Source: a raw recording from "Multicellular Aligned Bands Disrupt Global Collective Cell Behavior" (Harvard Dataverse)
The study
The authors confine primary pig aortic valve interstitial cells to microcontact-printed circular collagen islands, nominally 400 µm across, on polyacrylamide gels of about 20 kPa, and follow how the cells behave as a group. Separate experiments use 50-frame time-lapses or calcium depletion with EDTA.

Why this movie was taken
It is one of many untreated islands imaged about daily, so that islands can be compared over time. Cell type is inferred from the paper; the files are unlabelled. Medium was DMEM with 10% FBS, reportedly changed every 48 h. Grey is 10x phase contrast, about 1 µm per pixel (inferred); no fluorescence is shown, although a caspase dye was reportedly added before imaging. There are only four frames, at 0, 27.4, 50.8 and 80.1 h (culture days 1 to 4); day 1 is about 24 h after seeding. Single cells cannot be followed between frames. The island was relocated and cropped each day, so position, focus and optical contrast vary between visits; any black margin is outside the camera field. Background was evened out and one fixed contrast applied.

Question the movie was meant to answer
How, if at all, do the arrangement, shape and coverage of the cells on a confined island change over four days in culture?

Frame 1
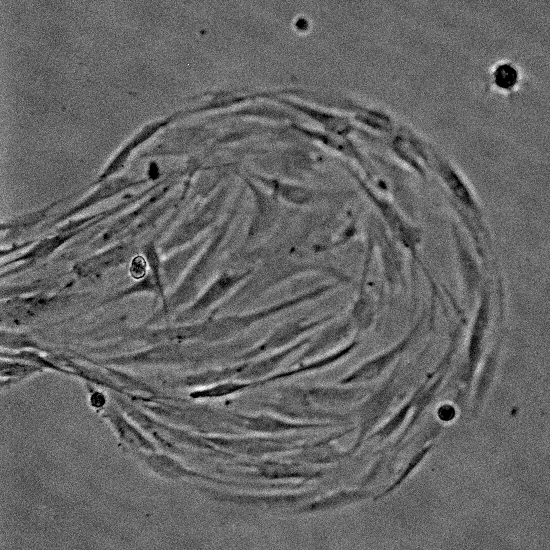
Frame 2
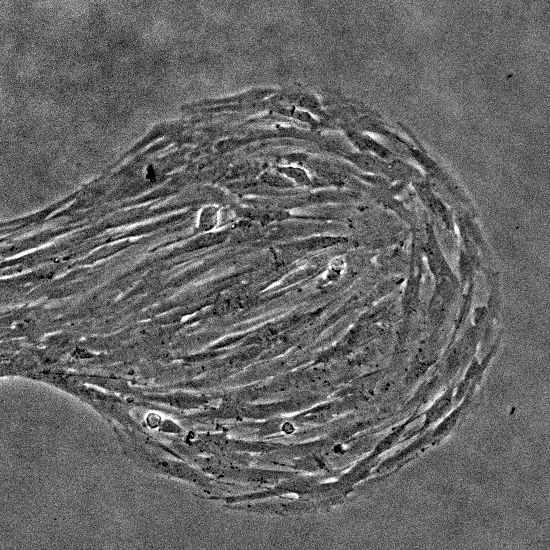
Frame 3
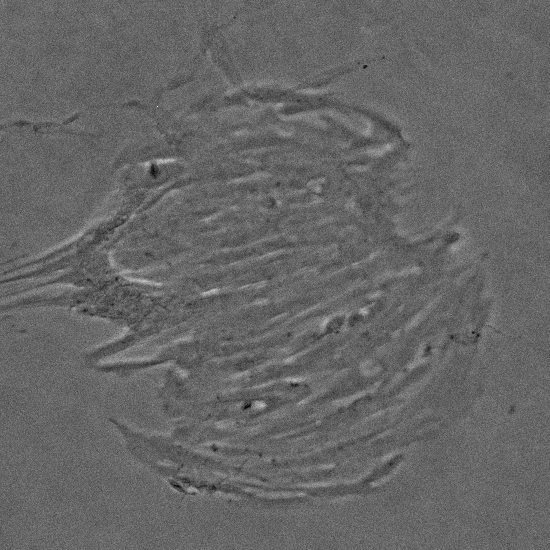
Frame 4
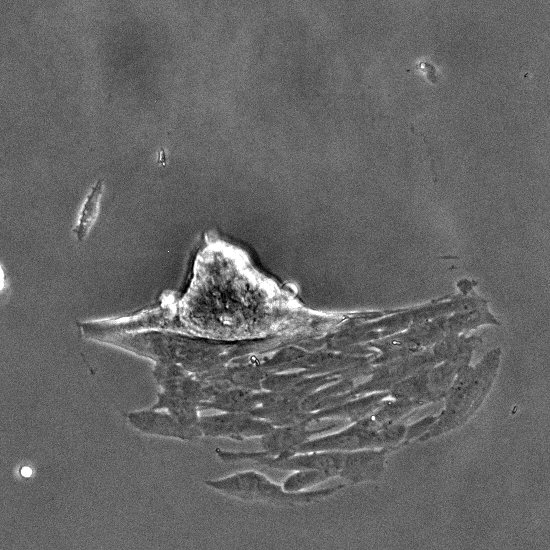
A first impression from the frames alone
The large tear seems to join two rim defects already open a day earlier. At 53 h the sheet has two separate rim breaks, one beside the bundle's base and one roughly opposite. At 80 h the new free edge runs approximately between those two places, and everything on one side of it has gone or compacted. It also follows the cell streams. Inference: paired notches at the two ends of one stream band could set where an aligned contractile sheet parts, so the 53 h rim would predict the 80 h tear. The daily gap hides the path, and peeling started by handling could give a similar result.

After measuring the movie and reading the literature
Half a cell sheet tore near earlier notches
On 1 of 4 islands of pig heart-valve cells, most of the upper half-sheet was lost or balled up by day 4, leaving an edge roughly along the cell streams that ends near, but not exactly at, two of three rim gaps seen a day earlier; whether the gaps guided the tear is untested.

What guided this tear cannot be tested here: that would need images every few minutes, force measurements, or made notches. What is seen is one through-tear in four islands.

The island carried an aligned sheet of valve cells joined on the left to a thick bundle. By frame 3 the bundle had halved in extent and the rim had three main gaps. By frame 4 the bundle and most of the upper half had gone, a dense clump sat left of centre on the new edge, and the lower half remained. Three debris particles tie the frames together to under 4 px, so neither a wrong island nor the daily cropping explains it; contrast processing could hide faint rim cells but not create a clump and an empty half-disc.

The first reader's geometry is roughly right but loose. The left tip matches the bundle-side notch in angle but lies 60 px outward. The right end is 46 px beyond the lower lip of the bay. The edge lies 28-56 px below the line joining the two and differs from the local streams by about 8-14 degrees. A third gap did not spread. If a tear must follow the streams, both ends land within 20 degrees of these gaps in a third of trials, and the gaps were chosen after the event.

A broader idea, that rims fail at stream ends, holds in 2 of 3 islands with a measurable frame 3 gap: here, within 13-17 degrees once a segmentation miss is removed, and in 10-2, within 2 degrees from small gaps, with a deep bay near a stream end a day later. It fails in 2-2, where a dent lay 75-87 degrees off. 10-2 did not part, and 1-1 had no clear gap. I therefore confine the shared-cause explanation (aligned pull loosening the rim, then half the sheet detaching) to this island, at about 40%. Loss of the bundle is a serious rival: only this island of the four had one attached, and only it tore. Disturbance at feeding is another.

The source paper could not be opened and the record is silent. I recall, unverified, that its abstract links band endpoints with detachment. The nearest paper I opened, PMC10008632, shows contractile smooth muscle sheets fracturing and balling into clusters; PMC13274700 shows aligned fibroblast sheets peeling from their edges after disturbance. The event is real and of a known kind. All that would be new is the paired-gap prediction, resting on one approximate case. Many islands imaged every 10-30 minutes, with and without bundles, would decide it.

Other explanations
1. Notches guided the tear (first reader), about 15%. For: both tear ends lie near gaps. Against: right-end miss of 46 px, edge 28-56 px off the joining line, third gap unextended, 0 of 3 other islands tore, and 10-2 had a deep bay at one stream end and lesser rim loss near the other without a through-tear by the last frame. Chance test: for a chord already along the streams, both ends fall within 20 deg of gaps in 33% of trials (24% at 15 deg, just under the observed 15.4 deg miss); for random ends 7% and 5%. I chose the gaps after seeing the tear, so even these favour the claim.
2. The bundle parted and its recoil or lost anchorage brought down the half it fed, about 25%. For: its extent halves from frame 2 to 3 (177 to about 91 px), it is gone in frame 4, and the clump lies on its side of the disc. Only this island of the four has such a bundle attached, and only this one tore. Against: one island; order hidden.
3. Handling, medium change or dye addition peeled a weakened edge, about 15% alone and a possible trigger of any of these. PMC13274700 states that such disturbance triggers peeling from the edges. No record of handling per island is available.
4. Imaging or processing artefact, under 2%. Cropping, background division and fixed contrast could blur faint rim cells (as at 320-345 deg) but cannot make a clump and empty half-disc; debris fixes island identity.
The remainder is unassigned.

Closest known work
Nearest opened: PMC10008632: contractile smooth muscle sheets open a hole that grows as brittle fracture, retract, tear off and form compact 3D clusters; blebbistatin reduces detachment. Same: a contractile cell layer parting and leaving a compact clump. Differs: holes in unconfined sheets, not paired rim gaps on a printed disc; the passages read do not report prediction of a tear from earlier rim gaps. Left as new: only the untested paired-gap prediction, from one island.
PMC13274700 (opened): dense aligned fibroblast sheets spontaneously peel from the edges, triggered by shaking or medium change, and contract most along the alignment. Same: edge-started detachment and alignment. Differs: cut perimeter, whole-sheet peel, no notch pairing.
PMC13469578 (opened): model of interior hole formation near nematic defects, not rim tears.
PMC10778193 (opened) and PMC3482191 (opened): valve-cell spheroids and nodules; the passages found do not describe rim tearing.
PMC12262410 (search extract only): fissuring of valve endothelial monolayers; different cell type.
PMC10334361: could not be opened.

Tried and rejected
Whole-body cross-correlation of frames 3 and 4 (NCC about 0.1) could not register them; debris was used instead. Automatic rim segmentation in a check failed on most frame 1-2 images of visibly covered islands; those numbers are not used. Near-exact agreement of gap and stream axes in 22-1 was withdrawn after removing the 320-345 deg segmentation miss. 'Rim fails at stream ends' as a general rule was dropped because of 2-2. Two edge-detection columns (x=440, 450) hit substrate remnants and were dropped. Lip motion from template matching is only suggestive (0.46). Notch positions were marked by hand.

